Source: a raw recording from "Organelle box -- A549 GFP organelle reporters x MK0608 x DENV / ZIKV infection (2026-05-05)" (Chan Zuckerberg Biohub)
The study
Live human A549 lung adenocarcinoma cells carrying one GFP organelle marker and one mCherry virus reporter are imaged with or without dengue or Zika virus, in the antiviral MK-0608 (blocks viral genome replication) or its solvent DMSO.

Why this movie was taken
It is one of 16 fields of well D3, uninfected with 30 µM MK-0608, a virus-free drug control; well D2 is uninfected with DMSO. Four panels show one field: top left, GFP-G3BP1, a stress granule marker; top right, label-free phase, one plane; bottom left, mCherry pAL40, a dengue infection sensor; bottom right, merge (GFP green, mCherry magenta). From general knowledge, such sensors are anchored in the endoplasmic reticulum and move into the nucleus when cut by the viral protease. Spinning-disk confocal, 0.353 µm per pixel; 4 frames, at 0, 6, 12 and 18 h after the first. Drug timing is not stated. GFP is a maximum projection that may not span the full cell depth. Fluorescence is reduced in size, shown at gamma 0.7, and can saturate; bleaching, drift and focus are uncorrected. Cells can move, divide or detach unseen between frames.

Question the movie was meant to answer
Without virus but with MK-0608, how do G3BP1, the sensor and the cells look over 18 h, and does anything change?

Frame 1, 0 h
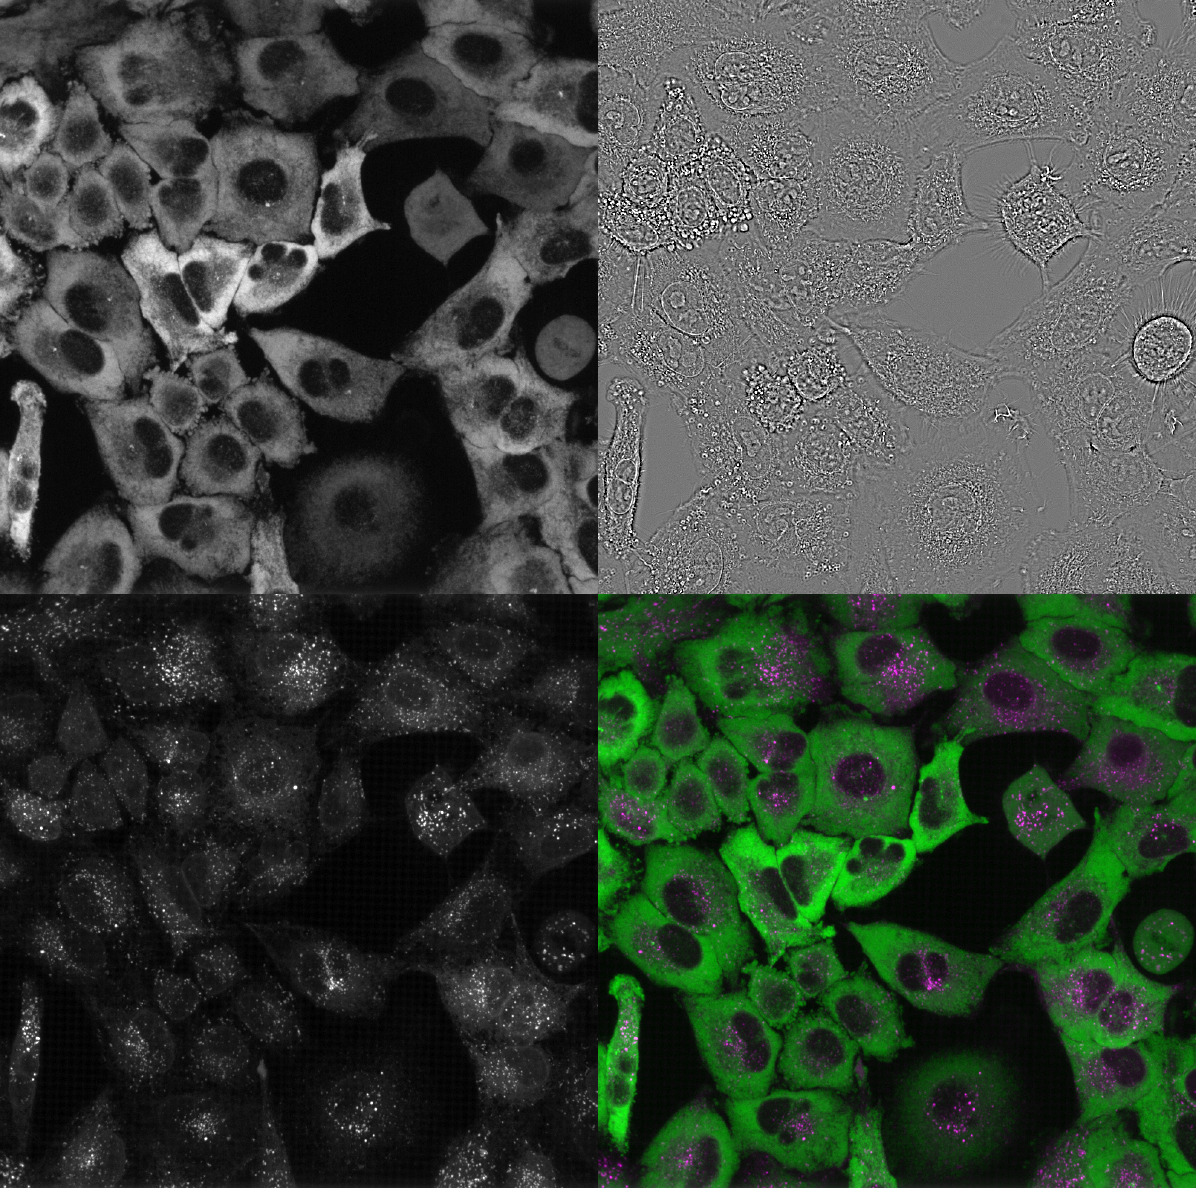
These are A549 lung epithelial cells without virus, kept in MK-0608, an adenosine analogue that, once phosphorylated in cells, blocks the viral RNA polymerase. The field tests whether the drug alone disturbs them. G3BP1 is an RNA-binding protein that normally stays dispersed in the cytoplasm. When translation initiation stalls, released mRNAs help it condense into stress granules. The sensor should stay tethered to the endoplasmic reticulum unless dengue protease frees its mCherry to enter the nucleus.

The cells start largely unstressed by this marker: G3BP1 is diffuse and mostly excluded from nuclei, and the few small bright dots in some cells fall short of a clear stress granule response. Its level varies severalfold between neighbours, probably through uneven reporter expression. The sensor shows no clear nuclear accumulation, as expected without protease. Its faint cytoplasmic signal is accompanied by many puncta, often beside the nucleus, perhaps mCherry persisting in lysosomes.

Most cells are spread in a patchy layer, and some are cycling. One rounded cell held by retraction fibres is probably in metaphase, since G3BP1 fills it around a darker central band. A second, diamond-shaped cell standing in a bare area also has retraction fibres and G3BP1 throughout, broken only by two small dark patches instead of a nucleus, so it too may be in mitosis. Several other cells have paired or lobed nuclei, and some clusters carry refractile granules, possibly lipid droplets or vacuoles. Both features are also present at the start in DMSO-treated cells, so neither is specific to the drug.

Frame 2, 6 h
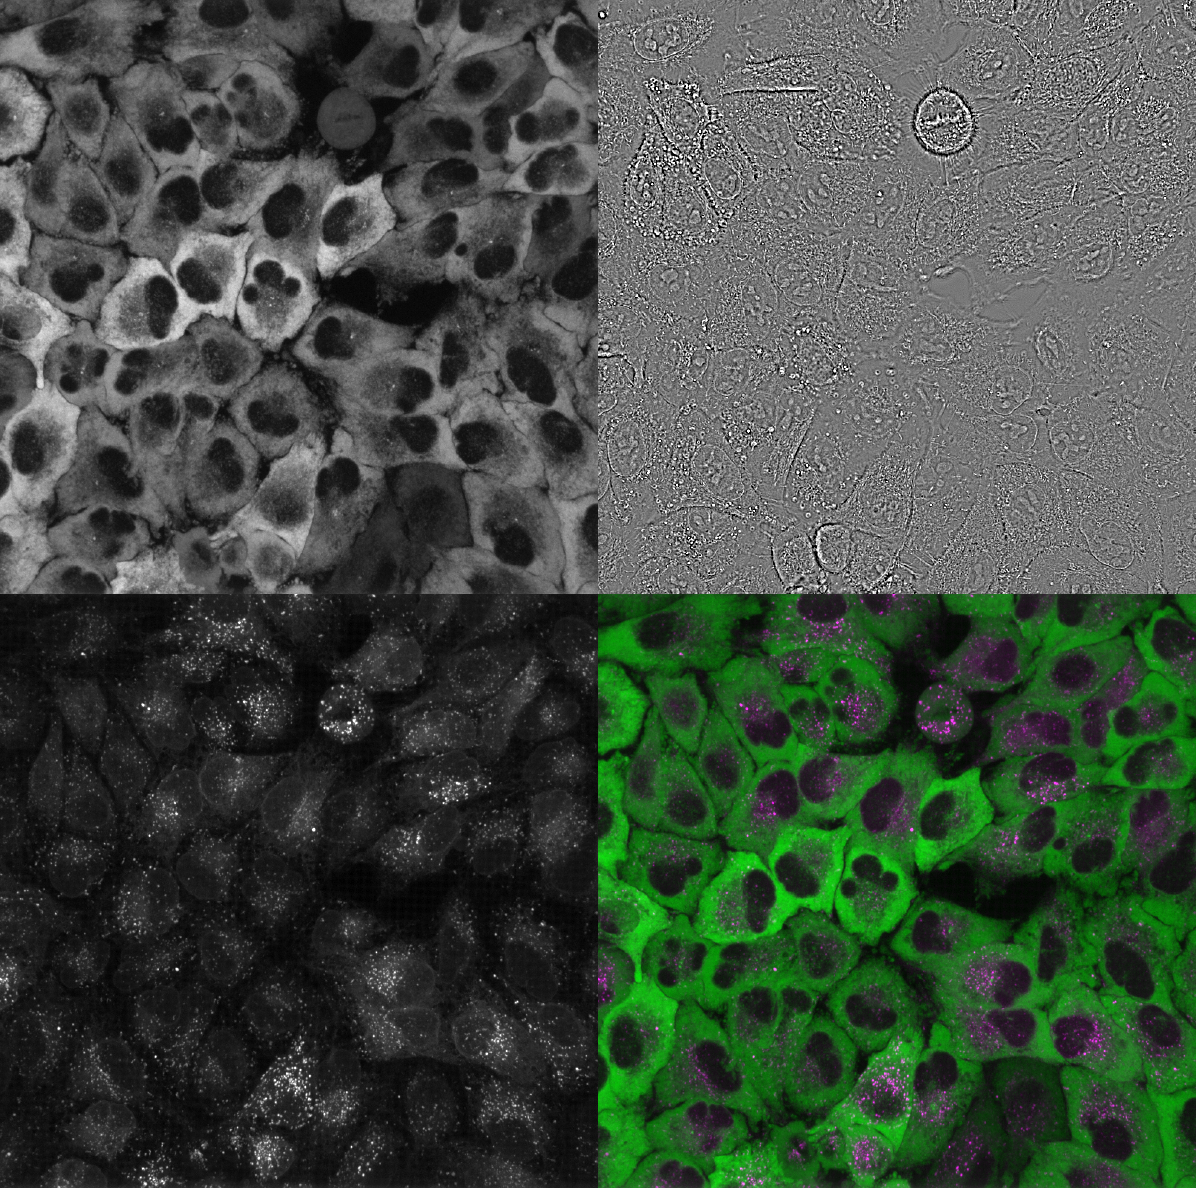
The cells have closed most of the gaps in their layer and stay capable of entering mitosis in the drug. The broad bare areas have shrunk to a small central hole and narrow seams, with more cells packed into the field. Migration and spreading into free space probably did much of this, since six hours is short against the roughly one-day A549 cycle, though division may have contributed. Near the top, a newly rounded cell has a sharp equatorial band in phase, consistent with chromosomes at metaphase. The earlier rounded cell is no longer round where it was, but its outcome was missed.

G3BP1 remains diffuse and cytoplasmic, so crowding and continued culture have not provoked an evident stress granule response. The sensor still shows no clear nuclear accumulation and keeps its puncta. Lobed nuclei remain common, and what is probably the same strongly expressing cell keeps its three-part nucleus, suggesting a stable abnormality rather than acute fragmentation.

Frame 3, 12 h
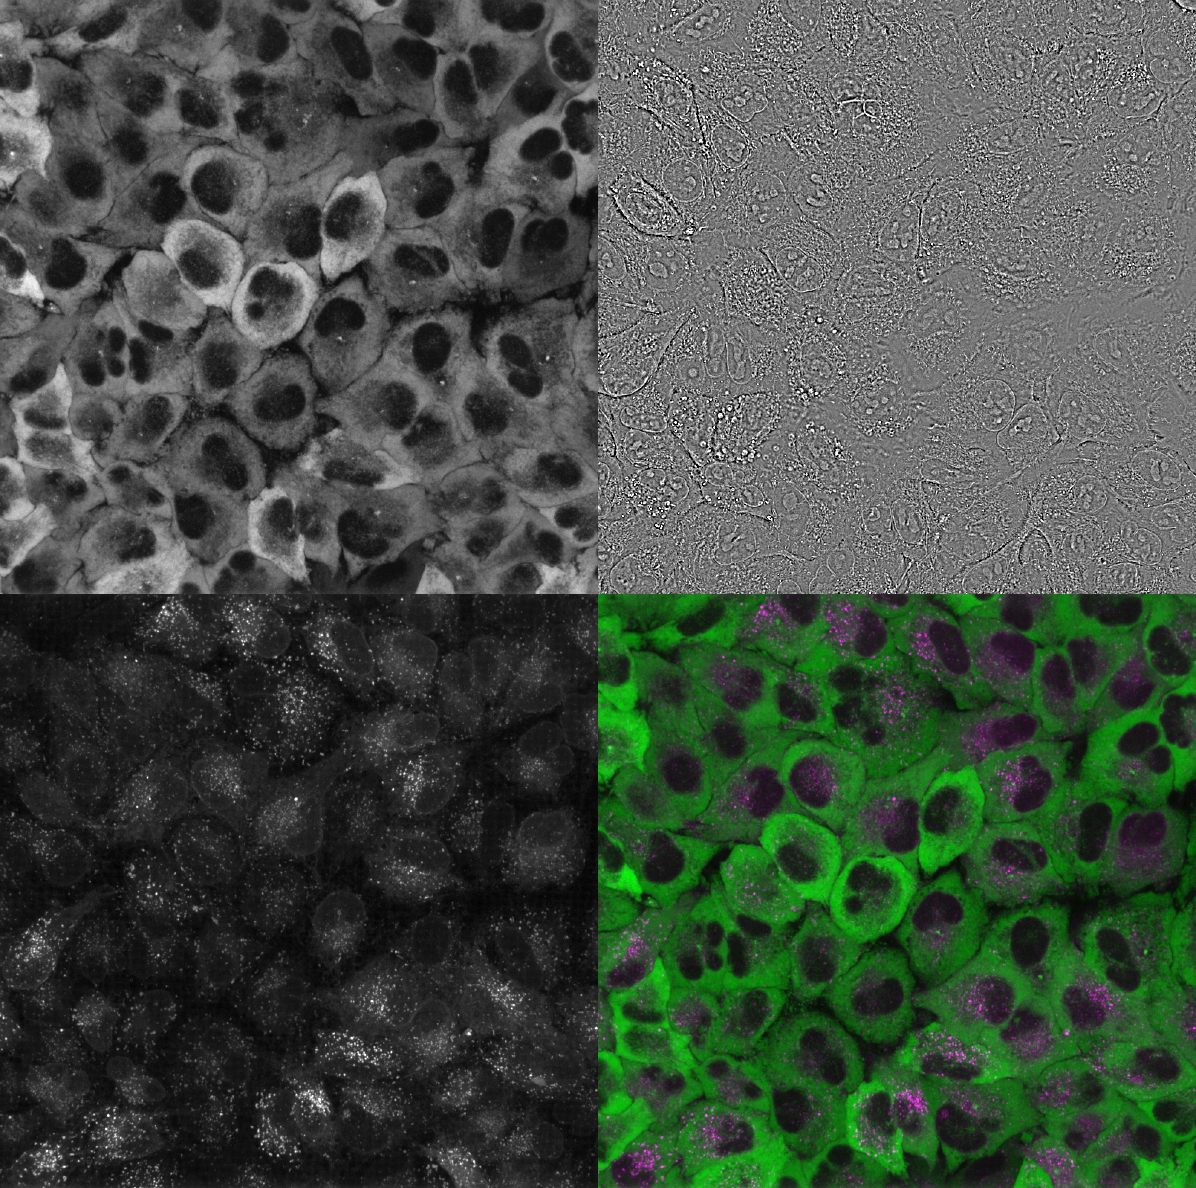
The cells have nearly completed the layer, leaving only about 4% of the field bare, and they are still moving through the cell cycle as they rearrange. Neighbours have spread across the central hole, and borders between cells are tighter. At least one division probably finished: toward the left edge, where a single strongly G3BP1-expressing cell with a large nucleus (about 190 µm²) sat at 6 h, two similarly bright cells lie side by side with parallel, flattened nuclei of about 90 to 110 µm², as expected of recent daughters, although a neighbour moving in is possible. The metaphase-like cell has gone from its place, its outcome unseen.

Of the four strongly expressing neighbours near the centre, three are still recognisable. In the place of the fourth lies a dimmer, granular cell with G3BP1 across the region where its nucleus should be and no nuclear outline in phase. It is possibly that cell entering mitosis, when the nuclear envelope breaks down and cytoplasmic proteins mix in, but it has not rounded, and a nucleus outside the imaged depth could look similar.

G3BP1 stays diffuse with only rare specks, so translation is probably not broadly stalled. The sensor still shows perinuclear puncta without clear nuclear accumulation, as expected without viral protease. Multilobed nuclei persist, including in one of the strongly expressing central cells, without spreading into obvious fragmentation or death.

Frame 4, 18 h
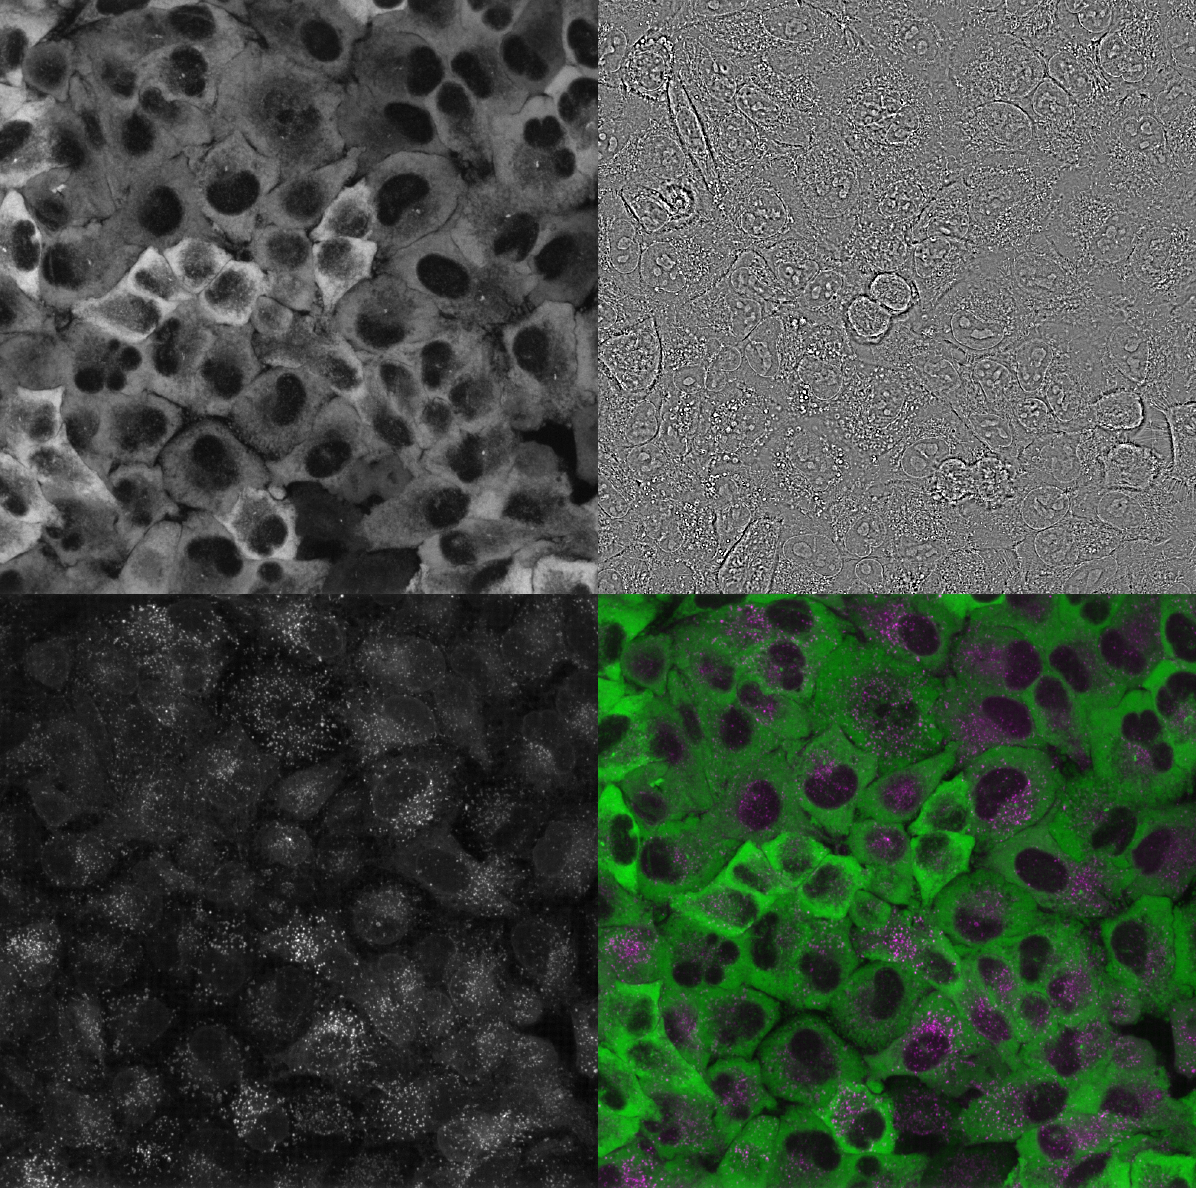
The cells are still dividing in MK-0608, and one is caught in the act. The granular rounded pair in the lower part of the field is a single dumbbell-shaped cell in late mitosis: G3BP1 runs continuously through its waist and fills both lobes, each with a small darker patch that probably marks a separated chromosome set, as expected while a cleavage furrow closes. Higher up, two small, rounded cells pressed together in phase are probably fresh daughters.

Near the centre, the strongly G3BP1-expressing group now has six small cells, four clustered and two stacked. Their similar expression and mostly smaller nuclei, about 100 to 170 µm² against 170 to 205 µm² in the three cells clearly recognisable at 12 h, point to unseen divisions. Four such neighbours were present at 6 h and one was possibly entering mitosis at 12 h, so at least two divisions are needed, but which cell gave rise to which is uncertain. The cell with the three-lobed nucleus is no longer recognisable and may have divided. Another cell near the left keeps its multilobed nucleus.

The layer has packed more cells in but reopened a small gap near the right edge, where cells have rounded margins and fine fibres cross the bare strip, as expected when cells retract. G3BP1 remains diffuse with only rare specks, and the sensor stays punctate without clear nuclear accumulation. Over 18 h, this field gives no evident stress granule response or false sensor activation.

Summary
Uninfected A549 cells in MK-0608 spread, divided and packed into a nearly continuous layer. G3BP1 is a cytoplasmic RNA-binding protein that condenses with stalled mRNAs when translation initiation fails. It stayed diffuse, with only rare specks, in every frame. The sensor's mCherry should leave its endoplasmic reticulum anchor only when viral protease cuts it, as in a published sensor of this kind (PMC9640912), and it showed no clear nuclear accumulation.

At 0 h the cells formed a patchy layer with about a quarter of the field bare, one probable metaphase cell and a second possible mitotic cell. By 6 h they had closed most gaps, largely by spreading and migration, and another cell was at metaphase. By 12 h only narrow seams remained, a bright pair near the left edge were probably daughters, and one of four strongly expressing central neighbours was possibly entering mitosis. By 18 h that group had become six small cells, which needs at least two unseen divisions. A rounded pair nearby was probably newly divided, a dumbbell-shaped cell was completing mitosis, and a small gap had reopened near the right edge.

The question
The movie largely answers it for these markers. All four frames show diffuse G3BP1 and a punctate sensor without clear nuclear signal, so this field gives no evident stress granule response or false sensor activation. Typical sensor signal over nuclei was about equal to that in the surrounding cytoplasm, as in DMSO fields. Cells did change: they filled the gaps by 6 to 12 h, and mitotic cells at 0, 6 and 18 h show that the drug did not abolish proliferation. By a rough count they rose from about 50 to about 85, partly by moving in. I saw no widespread death. Three DMSO fields also filled their gaps and gained cells, by roughly 1.4 to 2.1 times against 2.0 to 2.4 times in three drug fields by the same automated nuclear count. That gives no sign of slowed growth, but starting densities differed and fields of one well are not independent. Brief granules could be missed between frames. Excluding subtler effects needs replicate wells and the drug timing.

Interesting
1. Strongly expressing neighbours near the centre went from four at 6 h to six smaller cells at 18 h, with one possibly entering mitosis at 12 h. They may be related cells sharing reporter level and cycle phase. I am confident that some divided, less so in how many and in kinship. Imaging every 10 minutes with lineage tracking would test both.

2. Lobed or multipart nuclei are common from 0 h and are also present in DMSO fields, so they are a feature of this cell line rather than an effect specific to the drug. A cell with a three-part nucleus may have divided. The shapes could reflect earlier mitotic errors or deeply lobed single nuclei. A DNA dye and lamin staining, with lineage tracking, would separate these and show whether daughters inherit the defect.

3. The sensor puncta persist and often gather beside nuclei, while in the metaphase cells at 0 and 6 h they lie mostly around the periphery. They may be lysosomes holding mCherry, which resists acid quenching (PMC3931630), displaced by the spindle. Similar puncta in DMSO fields argue against a drug effect, but their identity is a guess. LAMP1 or LysoTracker labelling would test it, with untagged cells to exclude autofluorescence.

